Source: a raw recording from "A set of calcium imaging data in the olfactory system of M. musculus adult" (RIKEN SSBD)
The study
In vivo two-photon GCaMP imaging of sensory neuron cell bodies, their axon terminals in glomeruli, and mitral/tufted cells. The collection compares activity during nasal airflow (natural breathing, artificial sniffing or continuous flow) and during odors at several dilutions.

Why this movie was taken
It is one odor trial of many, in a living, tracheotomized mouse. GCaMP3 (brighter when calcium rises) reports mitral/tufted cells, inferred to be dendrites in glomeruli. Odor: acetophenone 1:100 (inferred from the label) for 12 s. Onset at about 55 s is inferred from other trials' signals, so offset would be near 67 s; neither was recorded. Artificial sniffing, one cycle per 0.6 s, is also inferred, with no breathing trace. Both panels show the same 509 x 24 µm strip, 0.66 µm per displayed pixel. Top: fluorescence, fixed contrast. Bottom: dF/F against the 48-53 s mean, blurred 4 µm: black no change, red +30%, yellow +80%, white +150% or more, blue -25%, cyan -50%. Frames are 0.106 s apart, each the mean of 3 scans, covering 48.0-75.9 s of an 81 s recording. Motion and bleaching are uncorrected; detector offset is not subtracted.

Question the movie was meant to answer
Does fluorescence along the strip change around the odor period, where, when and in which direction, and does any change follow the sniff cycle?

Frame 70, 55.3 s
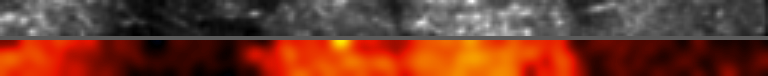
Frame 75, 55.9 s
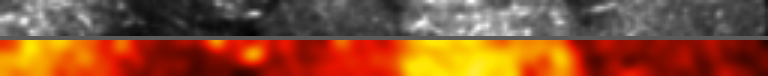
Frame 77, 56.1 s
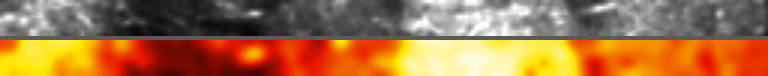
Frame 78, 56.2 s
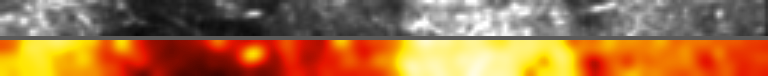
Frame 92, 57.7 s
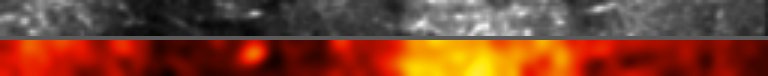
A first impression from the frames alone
One apparent glomerulus splits into fast-adapting and sustained compartments within a few sniffs. Frames: at 55.2-55.3 s the whole patch rises almost evenly. At 55.9-56.2 s the inner zone already lags, and from 57.5 s it is close to its mean in several frames, nearly at zero at 63.1 s, while the neighbouring zone and hot spot rise again with the waves through 66.2 s. The notes treat this patch as one unit, so its modest average hides two behaviours. Established knowledge: sister tufts share sensory input but mitral and tufted cells differ in direct drive and inhibition. Inference: the compartments may be tufts of different cell types, differently inhibited subregions, or two abutting glomeruli.

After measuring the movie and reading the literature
Fast-fading and lasting signals interleave in one patch
In one small patch of one mouse's smell centre, some spots lost about four fifths of their signal within a few sniffs of a steady odor while strands beside them kept responding, with nearly the same map in all four trials of that one odor.

What is missing comes first. Nothing here shows a glomerular border, a depth stack, a cell type or a second odor, so the reader's phrase 'one glomerulus' and its causes are untested. The count is one patch in one strip, with one odor, in four trials.

What is seen is sturdy. The patch rises together at odor onset. Within a few sniffs the inner zone loses about four fifths of its signal, while the zone nearer the broad patch loses about half and keeps a strong 0.6 s rhythm. In 4 of 4 trials the inner zone keeps 0.18-0.24 of its first peak during the second half of the odor, and the near zone 0.46-0.59. Of 4,032 oversampled pixels, 24% were fast in all four trials, 43% sustained in all four, and 5% changed class.

The geometry differs from the claim. A second fast zone lies further left, and between the two runs a sustained strand whose trace follows the near zone. A single straight border through the patch therefore does not explain it, though interlocking glomeruli could.

Could the processing make this? Each frame averages three scans, the image is lightly smoothed and the strip is one thin plane. Smoothing and out-of-focus light would blend zones and can hide their borders or depth, but would not by themselves create different time courses. The averaging of trials is not responsible, as each trial shows it. Changing the assumed gamma hardly moves the ratios. When the near zone is at the same level, the inner zone reads 0.49-0.50 early and 0.22-0.26 late, while the strand does not change, so one signal through a fixed nonlinearity fails. Lateral motion is too small; depth motion was not measured. Light from the broad patch affects the right edge only.

Against a clean two-part picture: many pixels are intermediate, the lower inner zone is in between, a dim spot varies between trials, and a two-component factorisation isolates the fast part in only two of four trials. I claim differing adaptation, not exactly two compartments.

Sister M/T cells with a shared early transient and later divergence are known (PMC5890244), as is diversity among sister tufted cells (PMC6597857) and mixed-input microdomains in about 5% of normal glomeruli (PMC6265328). What is left is a repeatable map of adaptation at this site. The probable source paper was not readable, so it may already contain it.

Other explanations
1. Two or more abutting or depth-overlapping glomeruli: 0.37. Against a single straight border: sustained strand between the fast zones, 4/4 trials. Interdigitated borders are not excluded.
2. Passing dendrites or juxtaglomerular cells beside or under a tuft: 0.16. Not tested.
3. Bleed-through from the broad patch: real at x > 378 (ratio climbs to 1.1), but flat at 0.57-0.64 for x 336-372; near, strand and hot spot stay active after the odor (0.37-0.76) while the broad patch is 0.02 to -0.15, 4/4 trials. 0.04 for the main split.
4. Motion or focus: image shift below 0.1 px when the split appears; a 0.5-0.6 px shift changes ROIs by under 2%. Depth motion not directly measured. 0.02.
5. Display coding or indicator nonlinearity: other gamma exponents move inner only to 0.19-0.24 and near to 0.48-0.59; matched-level test above rejects a static curve. 0.01.
These and one-glomerulus (0.4) are alternatives for what the elements are.

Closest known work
NEAREST OPENED: PMC5890244, mouse M72 sister M/T cells share an early excitatory transient for the strongest ligand, then diverge. Same form. Differs: electrodes, awake, no map. PMC6597857 (opened): sister tufted cells of one glomerulus differ in latency, rise and duration under artificial inhalation; cell bodies, single-inhalation averages.
PMC6265328 (opened): microdomains from mixed sensory axons in 4.8% of glomeruli in OMP+/- mice and also in OMP+/+ GCaMP3 mice; input side, odor tuning.
PMC8059884 (opened): adapting and sustained glutamate drive between glomeruli and odors.
PMC8270923 (opened): two sensitivity profiles inside Xenopus glomeruli, presynaptic.
PMC6175855 (opened): neuropil treated as one signal. PMC3610170 (opened): nothing on subregions in the passages read. PMC4585128 (not opened, abstract): habituation of whole glomeruli.
LEFT AS NEW: only a repeatable map of differing adaptation across a mouse M/T glomerular patch, at this one site.

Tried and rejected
- Two simple halves: rejected.
- One signal with a static nonlinearity, wrong gamma: rejected, 4/4 trials.
- Bleed-through as main cause: rejected inside x 336-372, accepted for x > 378. Adding the broad trace to explain inner gains R2 by at most 0.002.
- Lateral motion: rejected.
- Transient common to the whole strip: the dark stretch keeps 0.47-0.65.
- Different sniff phase: lags within about 0.03 s at 0.106 s sampling, not convincing.
- Exactly two components: not established; two-part factorisation failed to isolate the fast part in 2 of 4 trials.
- Dim spot in near as a third fast zone: not repeatable.

